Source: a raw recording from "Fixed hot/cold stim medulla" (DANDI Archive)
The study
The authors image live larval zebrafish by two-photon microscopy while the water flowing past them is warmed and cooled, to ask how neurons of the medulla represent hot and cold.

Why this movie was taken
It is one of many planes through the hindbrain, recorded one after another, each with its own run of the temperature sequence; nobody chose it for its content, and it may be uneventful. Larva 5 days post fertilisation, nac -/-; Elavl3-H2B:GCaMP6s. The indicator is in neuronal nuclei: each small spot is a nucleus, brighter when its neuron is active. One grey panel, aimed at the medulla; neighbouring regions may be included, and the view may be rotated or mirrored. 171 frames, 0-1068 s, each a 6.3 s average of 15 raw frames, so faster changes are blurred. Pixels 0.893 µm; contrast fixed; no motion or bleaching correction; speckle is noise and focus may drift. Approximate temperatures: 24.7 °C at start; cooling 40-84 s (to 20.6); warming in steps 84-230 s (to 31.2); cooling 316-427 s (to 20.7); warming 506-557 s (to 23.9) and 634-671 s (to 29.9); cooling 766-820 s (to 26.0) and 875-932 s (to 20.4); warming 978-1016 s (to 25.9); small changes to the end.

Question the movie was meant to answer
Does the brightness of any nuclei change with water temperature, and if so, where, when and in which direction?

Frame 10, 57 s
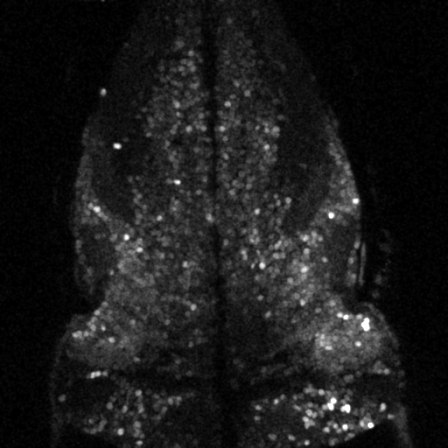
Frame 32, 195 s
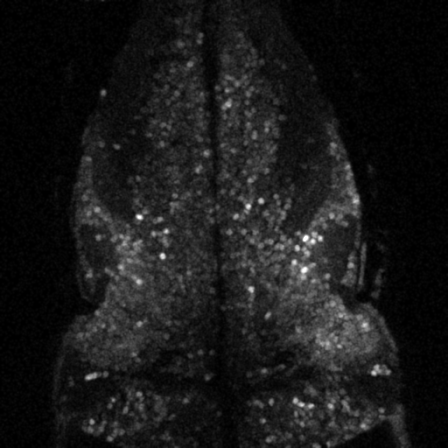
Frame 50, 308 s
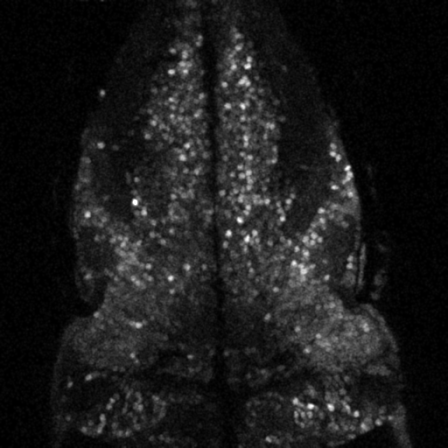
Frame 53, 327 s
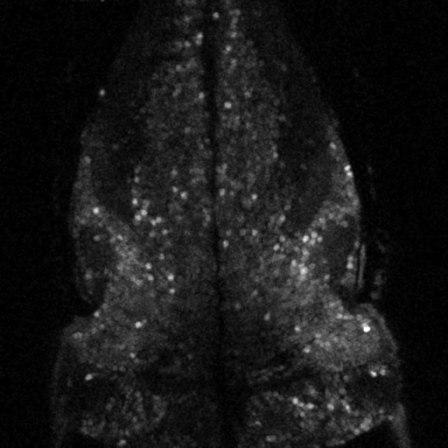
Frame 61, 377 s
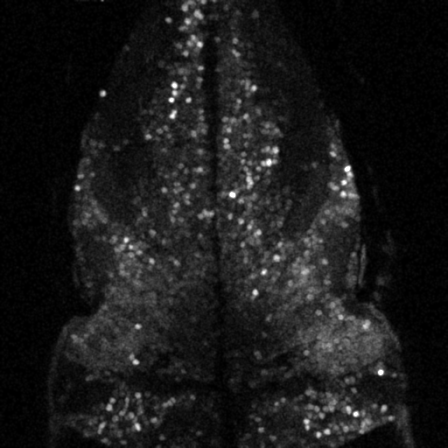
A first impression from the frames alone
Cooling seems to raise the probability of a collective caudal burst instead of setting firing directly. Frames show the caudal nuclei becoming active in all four major coolings, but at very different delays: about 10-17 s, over 40 s, under 7 s and about 20-30 s. Bursts then recur in steady cold (459, 503, 949 and 974 s) and fade during each warming from cold. The 792 s activity occurs while the water is still near 28 °C, so a fixed cold threshold fits poorly. My inference is that a shared excitable network is biased by cold or falling temperature, which is a probabilistic code. Other work reports less swimming by free larvae in steady cold, so bursts of ordinary swimming are not an obvious cause. Struggles, failed swims, autonomic output or arousal remain possible.

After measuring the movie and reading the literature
Cold makes one fish's hindbrain burst more often
In two neighbouring image planes of one young zebrafish, many nerve cells at the rear of the hindbrain flashed together about three times more often when the water was below about 23 °C, but two other planes of that fish and two other fish did not clearly show it, and movement, the likeliest cause, was not recorded.

The decisive tests for the reader's mechanism cannot be run here: there is no tail recording, no raw frame rate, and no matched plane in another fish. Where the general claim could be tested it mostly failed. Synchronous events were more frequent in cold in 2 of 4 planes of this larva and in 0 of 2 other larvae, where they were more frequent outside cold.

Within planes 9 and 10 the observation holds. A bilateral group of caudal nuclei flashes together (69 of 167; left-right r = 0.96). By a criterion scaled to each nucleus, bursts occupy 12 of 47 frames below 23 °C against 9 of 124 elsewhere, and 11 of 47 against 10 of 124 in plane 10. The result survives choosing nuclei from warm frames alone. It rests on three cold episodes per movie, with sharp bursts in two of three here and three of three in plane 10.

The reader's supporting arguments are weaker. Sharp bursts occur in two of the four coolings, not all. Their onsets, at 22.7 and 22.2 °C, agree in temperature though not in delay. The 792 s activity is a smooth hump resembling the start of the earlier large cooling, as a cooling-rate response would. Smooth cold nuclei and hot nuclei are present beside the bursting ones, so temperature also drives firing directly. Temperature level predicts bursts better than its rate of change.

Is the timing random? Burst onsets coincide between runs of nearly the same stimulus only at chance (11 of 23 for planes 9 and 10), but that test misses weak locking, and fast residuals do correlate slightly (r = 0.25, p = 0.007). Partly stimulus-locked timing is therefore possible, and a probabilistic code is not shown.

Processing could have contributed to size but hardly to synchrony. All nuclei are about 1.27 times brighter in cold, enlarging steps; the scaled criterion reduces the contrast from about 9-fold to about 3-fold. Averaging over 6.3 s merges neighbouring bursts and hides brief movements, so rates are lower bounds. Displacement, duplicates and saturation do not explain the bursts.

Movement attempts are the simplest cause: the bursts extend to other hindbrain regions, and swim-related neurons lie here. Against this, no displacement accompanied them, and free larvae swim less often in cold (PMC8456632), the nearest known work. One field-wide event in plane 17 near 20.7 °C, like published hypothermic waves, warns that this larva may be unusual. What remains new is a cold bias of collective bursts in two adjacent planes of one fish.

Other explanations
1. Fixed cold threshold plus cooling-rate response, deterministic. For: the two sharp onsets at 22.2 and 22.7 °C; plane 10 first large steps at 23.2, 23.7 and 22.6 °C on coolings that reach cold; the 792 s hump matches the early part of the 316 s cooling across cells (r = 0.73); fast residuals correlate weakly across runs (r 0.25 and 0.19, both p = 0.007). Against: burst onsets coincide across planes only at chance. Probability 0.2.

2. Shared excitable network biased by cold without movement (the reader's idea). For: cold bursts recruit alike patterns (r 0.51-0.88). Against: nothing here separates it from motor output. Probability 0.15.

3. Indicator and temperature: nuclei are 1.26-1.28 times brighter in cold, which enlarges steps. Against: it cannot create synchrony; the scaled criterion still gives about 3-fold; the cold rate at step >0.8 (21.3%, plane 10 25.5%) exceeds the other rate even at the easier >0.5 (8.9% in both). Decay after peaks is similar in main (0.51 cold, 0.52 other), slower in cold in plane 10 (0.39, 0.50) and not in plane 14 (0.39, 0.33). As full cause 0.05.

4. Abnormal or seizure-like state of this fish. For: plane 17 has one field-wide event near 20.7 °C, mean 16.5 to 55. Against: the main-movie bursts involve under 60% of nuclei and subside in one or two frames. Probability 0.06.

5. Flow pulsation (about 19 s spacing in main). Not periodic in planes 10 or 14. Probability 0.03. Focus or motion artefact: 0.01.

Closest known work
Nearest: PMC8456632 (passages read). Free larvae at steady 18-33 °C; from 26 to 18 °C the mean interval between bouts lengthens from 1 to 1.4 s. Same: temperature sets statistics of discrete motor events. Differs: opposite direction, free swimming, no neural imaging.

PMC10545542 (passages read): medial V2a reticulospinal neurons of the caudal medulla are active in forward swimming. Same: likely region. Differs: no temperature.

PMC6134141 (passages read): medial hindbrain stripe locked to swim bouts in restrained larvae. Same: hindbrain motor signal. Differs: no temperature.

PMC8996001 (passages read): cooling to about 11 °C, with calcium waves likened to spreading depolarisation and possible seizure-type activity. Same: cooling of larvae with nuclear GCaMP6s. Differs: much colder, no recurrent short bursts; it resembles the one plane-17 event.

Left as new: only that short collective caudal bursts were about three times more frequent below 23 °C in two adjacent planes of one larva.

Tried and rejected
- Delay from cooling onset as evidence for chance: rejected; the ramps differ in starting temperature and speed.
- Falling temperature as the driver: rejected by held-out fits. Pooled large steps at 18.5-23 °C: 9/41 frames cooling, 14/64 steady, 3/38 warming; above 26.5 °C cooling gives 1/47.
- Fully irregular timing across runs: not established. Onset coincidence is at chance for all three plane pairs (11 of 23, 11 of 23, 9 of 23), but fast residuals correlate (p = 0.007 in two of three pairs), and for main with plane 10 the test would catch half-locked bursts only 65% of the time and quarter-locked ones 8%.
- Circular selection of nuclei: the effect survives selection on warm frames in both planes, but not in plane 14 at the large threshold (2/49 against 7/122).
- Displacement as a movement sign: none in fish 62; present in fish 76 (0.73 against 0.32 px, p = 0.006), where synchronous events were mostly in warm water.
- Duplicate frames and saturation: excluded.

